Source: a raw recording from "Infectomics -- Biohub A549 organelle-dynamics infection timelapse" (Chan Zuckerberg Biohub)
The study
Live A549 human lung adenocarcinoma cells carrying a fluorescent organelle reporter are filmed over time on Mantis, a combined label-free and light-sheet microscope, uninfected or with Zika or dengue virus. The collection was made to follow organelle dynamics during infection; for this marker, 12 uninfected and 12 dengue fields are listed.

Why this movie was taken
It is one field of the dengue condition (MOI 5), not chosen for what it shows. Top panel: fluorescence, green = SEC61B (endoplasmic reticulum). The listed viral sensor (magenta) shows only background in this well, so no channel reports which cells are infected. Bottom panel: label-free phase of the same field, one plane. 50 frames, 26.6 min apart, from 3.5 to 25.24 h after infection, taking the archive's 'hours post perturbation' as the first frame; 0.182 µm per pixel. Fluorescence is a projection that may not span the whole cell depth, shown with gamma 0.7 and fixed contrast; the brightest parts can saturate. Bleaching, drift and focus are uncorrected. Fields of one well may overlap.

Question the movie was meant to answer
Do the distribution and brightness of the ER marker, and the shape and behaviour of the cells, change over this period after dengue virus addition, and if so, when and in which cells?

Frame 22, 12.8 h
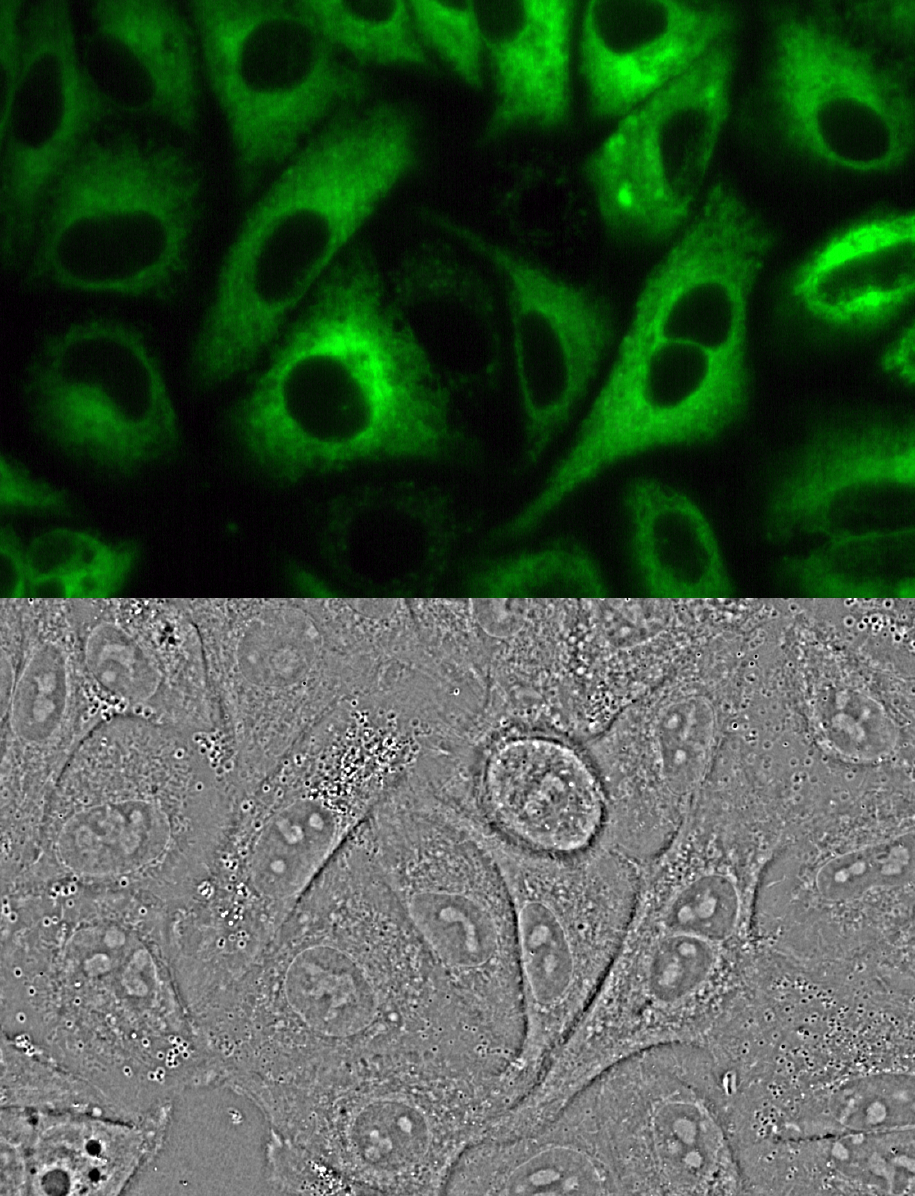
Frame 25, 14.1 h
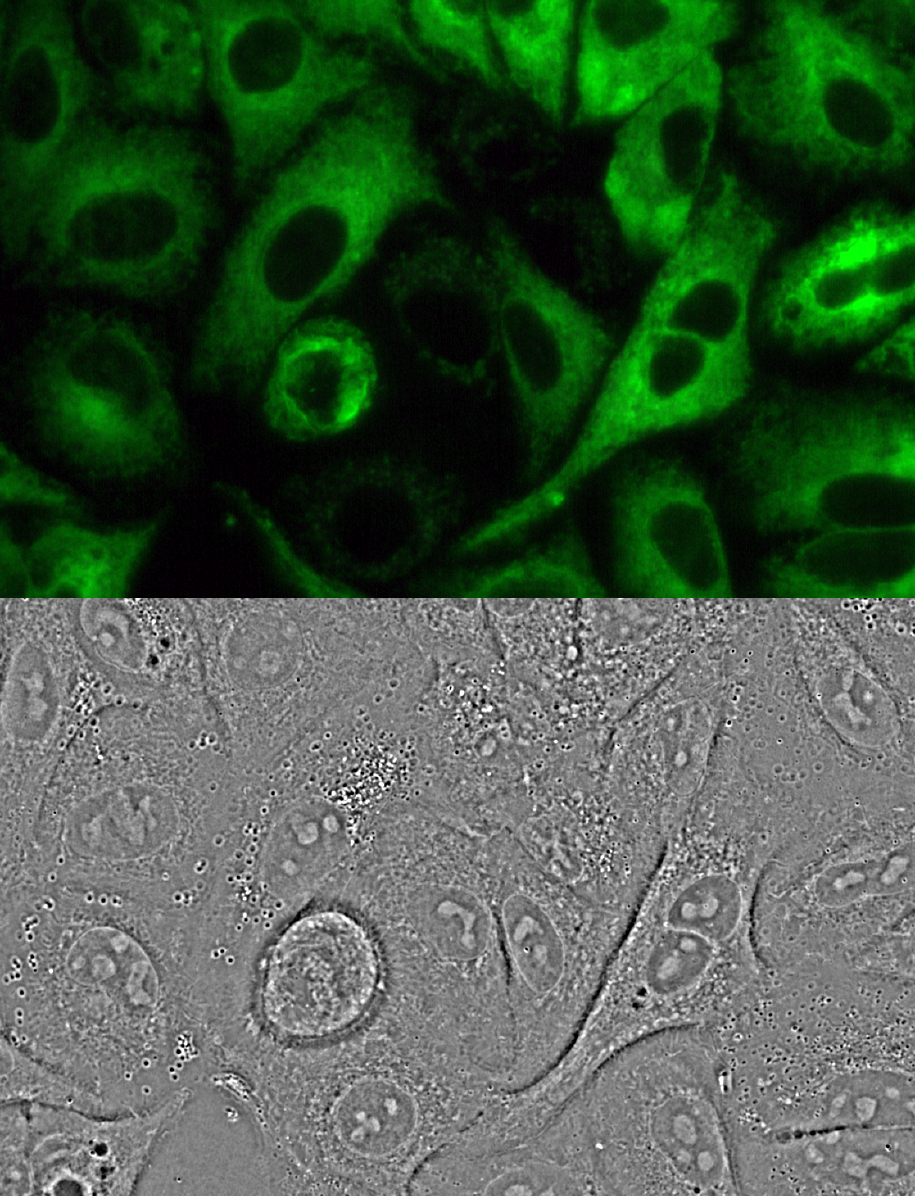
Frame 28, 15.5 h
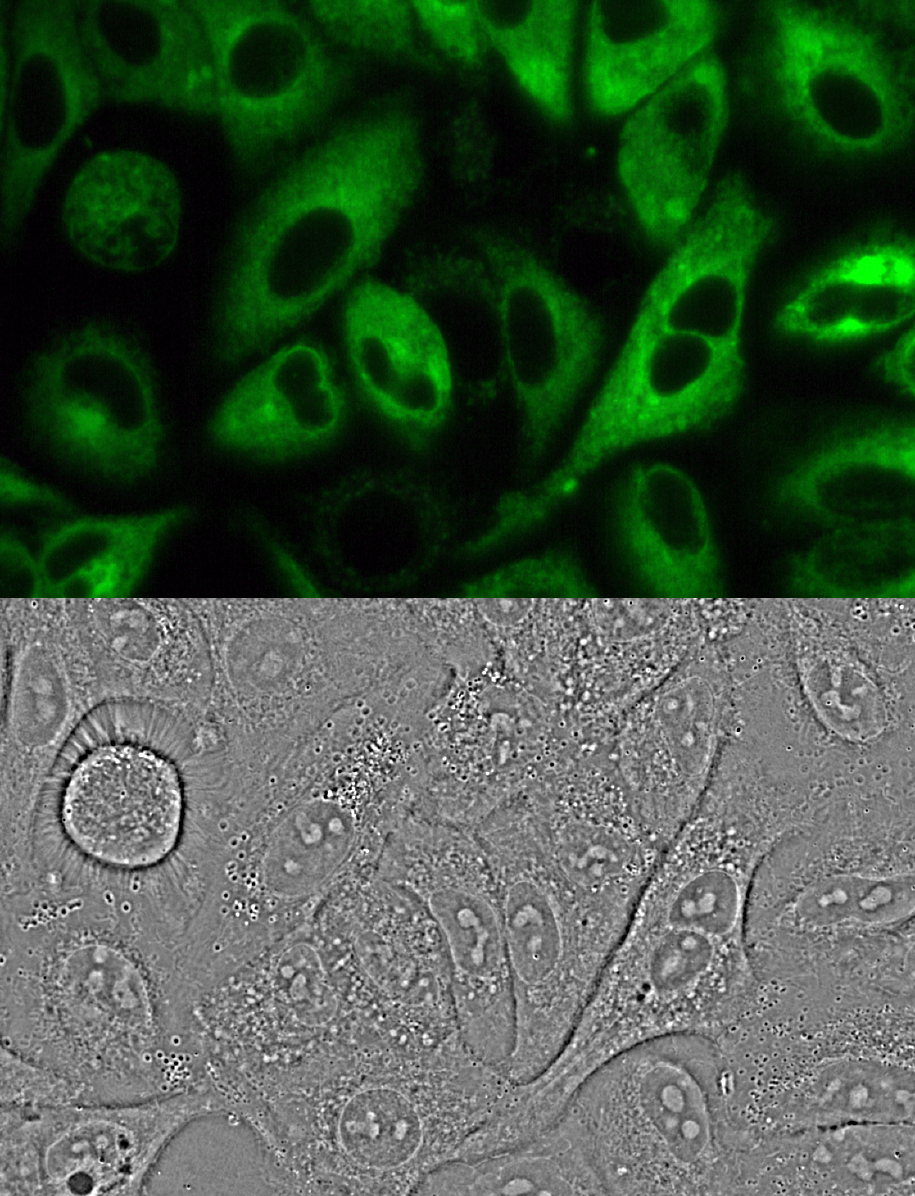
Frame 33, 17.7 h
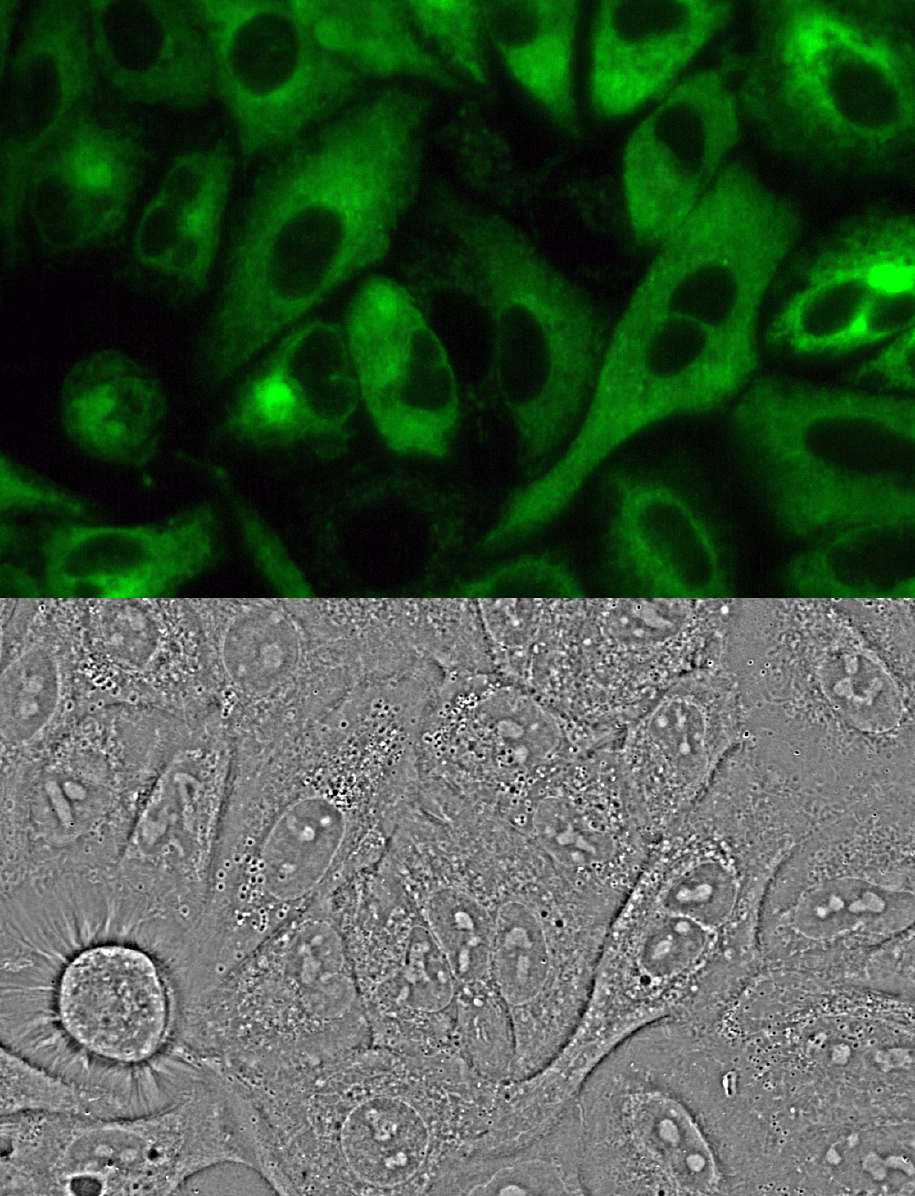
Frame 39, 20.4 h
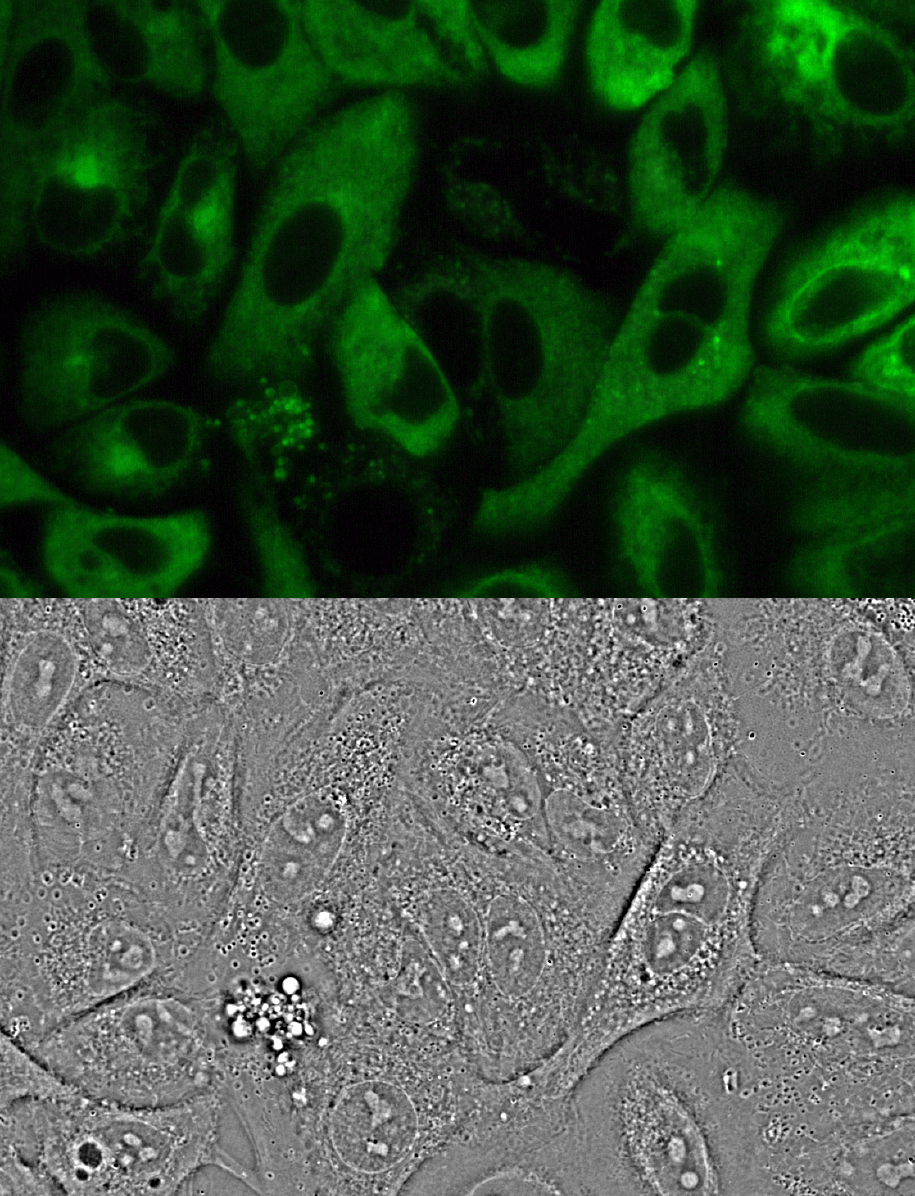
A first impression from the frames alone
Dense juxtanuclear ER evens out before mitotic rounding and returns unequally in the daughters. Seen: in the triangular cell a dense crescent (11.9-13.3 h) spreads around the nucleus by 13.7 h, just before rounding at 14.1 h; one daughter rebuilds a focus and its sister does not. In the large granular cell the ER is densest near 15.0 h, evens by about 17.3 h, and the cell rounds at 17.7 h; its lower daughter again shows dense ER by 19.9 h. Two cells with a gather, disperse, divide, regather sequence suggest that the cluster is held by something dismantled at mitotic entry, such as the interphase microtubule array. Inference: if the clusters are viral, replication membranes are reset and partitioned by the host cell cycle, which could give daughters different viral loads.

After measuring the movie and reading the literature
ER clump evens before division, even uninfected
A dense patch of endoplasmic reticulum beside the nucleus evened out before division in three of five cells checked, two of them uninfected, while in the dengue well three other clumps dissolved without division, so this is not good evidence that division resets or deals out viral membranes.

What this cannot test comes first. These cells carry no readout of infection, microtubules or centrosomes, so neither a viral nature of the ER clumps nor a microtubule tether can be shown. One of the first reader's two cells also fails a noise test.

What is there. In the large granular cell the clump's contrast falls from 5.01 to 2.25 in the six frames before rounding while mean perinuclear signal rises, so ER is redistributed rather than bleached. The triangular cell does gather ER (1.28-1.62 early, 2.96 at frame 22), but its later fall to 2.07 lies about within the 2.17-3.12 wander of an uninfected cell that did not divide, and a thick cap remains. Lasting inequality of daughters was seen in 1 of 3 divisions: the triangular cell's focus-bearing daughter fragments by frame 36. The granular cell's upper daughter also regathers, and a third mother without a visible focus gave two daughters with foci.

What controls show. Two of two uninfected cells followed kept a juxtanuclear crescent over 24 frames (1.66-2.37; 2.24-3.60), lost it just before dividing (to 1.20 and 1.44), and the second cell's daughters regained it. Uninfected sisters can differ too. Evening before division was clear in 3 of 5 cells with one-sided ER, within noise in one, and not visible in one other dengue-well cell.

What goes the other way. Three cells in two other fields of the dengue well lost strong foci with no division seen (4.99 to 1.77; 5.20 to 1.58; 3.52 to 1.46). The cell cycle does not explain these. The dengue-well foci are also tighter than control crescents, so they may be another structure, viral or stress-related. Fields of one well may overlap, so they are not independent.

Explanation. For the cells counted, I favour, at about 70%, host reorganisation of one-sided ER around division, with separate division-independent turnover of foci in the dengue well. Cause and mechanism are inferred. The projection may not span the cell and could turn a cap into a ring, which matters most for the triangular cell.

Literature. The nearest paper opened, PMC13337110, describes interphase ER sheets near nucleus and centrosome and their redistribution at mitotic entry. In PMC10754076, Zika ER compartments move independently of microtubules, against the proposed tether if the clumps were viral. No paper accompanies the data. Searches found nothing on flavivirus compartments through mitosis, but these movies cannot address it. What remains new is only a live example in another cell line.

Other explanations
1. First reader's: viral membranes reset and partitioned by mitosis, about 8%. For: foci are tighter in the dengue well; evening is tied in time to division in B, D and E. Against: the uninfected cells do a similar thing; a mother without a visible focus gave two daughters with foci; three dengue-well cells lost foci with no division seen: N1 4.99 to 1.77 (frames 26-33), N2 5.20 to 1.58 (26-34; fragments at 39), C 3.52 to 1.46 (36-42; earlier peak near saturation). That touches one of the reader's own refutations, but rates were not compared.
2. Division-independent focus loss (stress, infection stage or approaching death) that happened to precede division in B, about 15%. For: N1, N2, C. Against: uninfected D and E kept crescents for hours and lost them only before dividing. It may coexist with the leading explanation.
3. Geometry: nuclear rotation, cell thickening and a projection that may not span the cell could turn a cap into a ring. About 7% as the whole account; likely contributes to cell A, whose nucleus changes shape and orientation in frames 19-24.

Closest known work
Nearest, PMC13337110 (opened, passages): interphase ER sheets lie near nucleus and centrosome; on mitotic entry sheet proteins are distributed away from the centrosomes while tubular ER gathers there; wild-type daughters inherit similar amounts of ER. Same: juxtanuclear ER reorganised at mitotic entry. Differs: mainly HeLa, sheet and tubule markers, no virus, no SEC61B contrast over hours.
PMC10754076 (opened, passages): flaviviruses concentrate ER in perinuclear compartments. Same: perinuclear ER concentration. Differs: Zika compartment movement was unchanged by nocodazole, against a microtubule tether for viral clusters; keyword passages for mitosis, daughter and cell division returned nothing.
PMC6932760, PMC4554919 (abstracts only): microtubules in mitotic ER organisation, Drosophila.
Left as new: only a live SEC61B description in A549 of a known behaviour; nothing viral.

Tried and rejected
Automatic nucleus tracking fragmented B and lost C; replaced by hand seeds and convex outlines. Some daughter outlines are poor (F-mother, F-right, A-right 29), so those rest on the pictures. Bleaching: rejected for B, since peak falls while the ring mean rises. Rounding as cause: indices taken while cells were flat. Fluctuation baseline added: it removes cell A's evening as evidence and supports B, D and E. Projection: cannot be excluded, as only the archive's projection is available; it could blur a cap into a ring. Excerpting: all 50 frames exist, but some sequences were viewed at every second frame. Not run: rates of focus loss in dividing against non-dividing cells. Cannot be run here: viral marker, microtubule label, drug test.

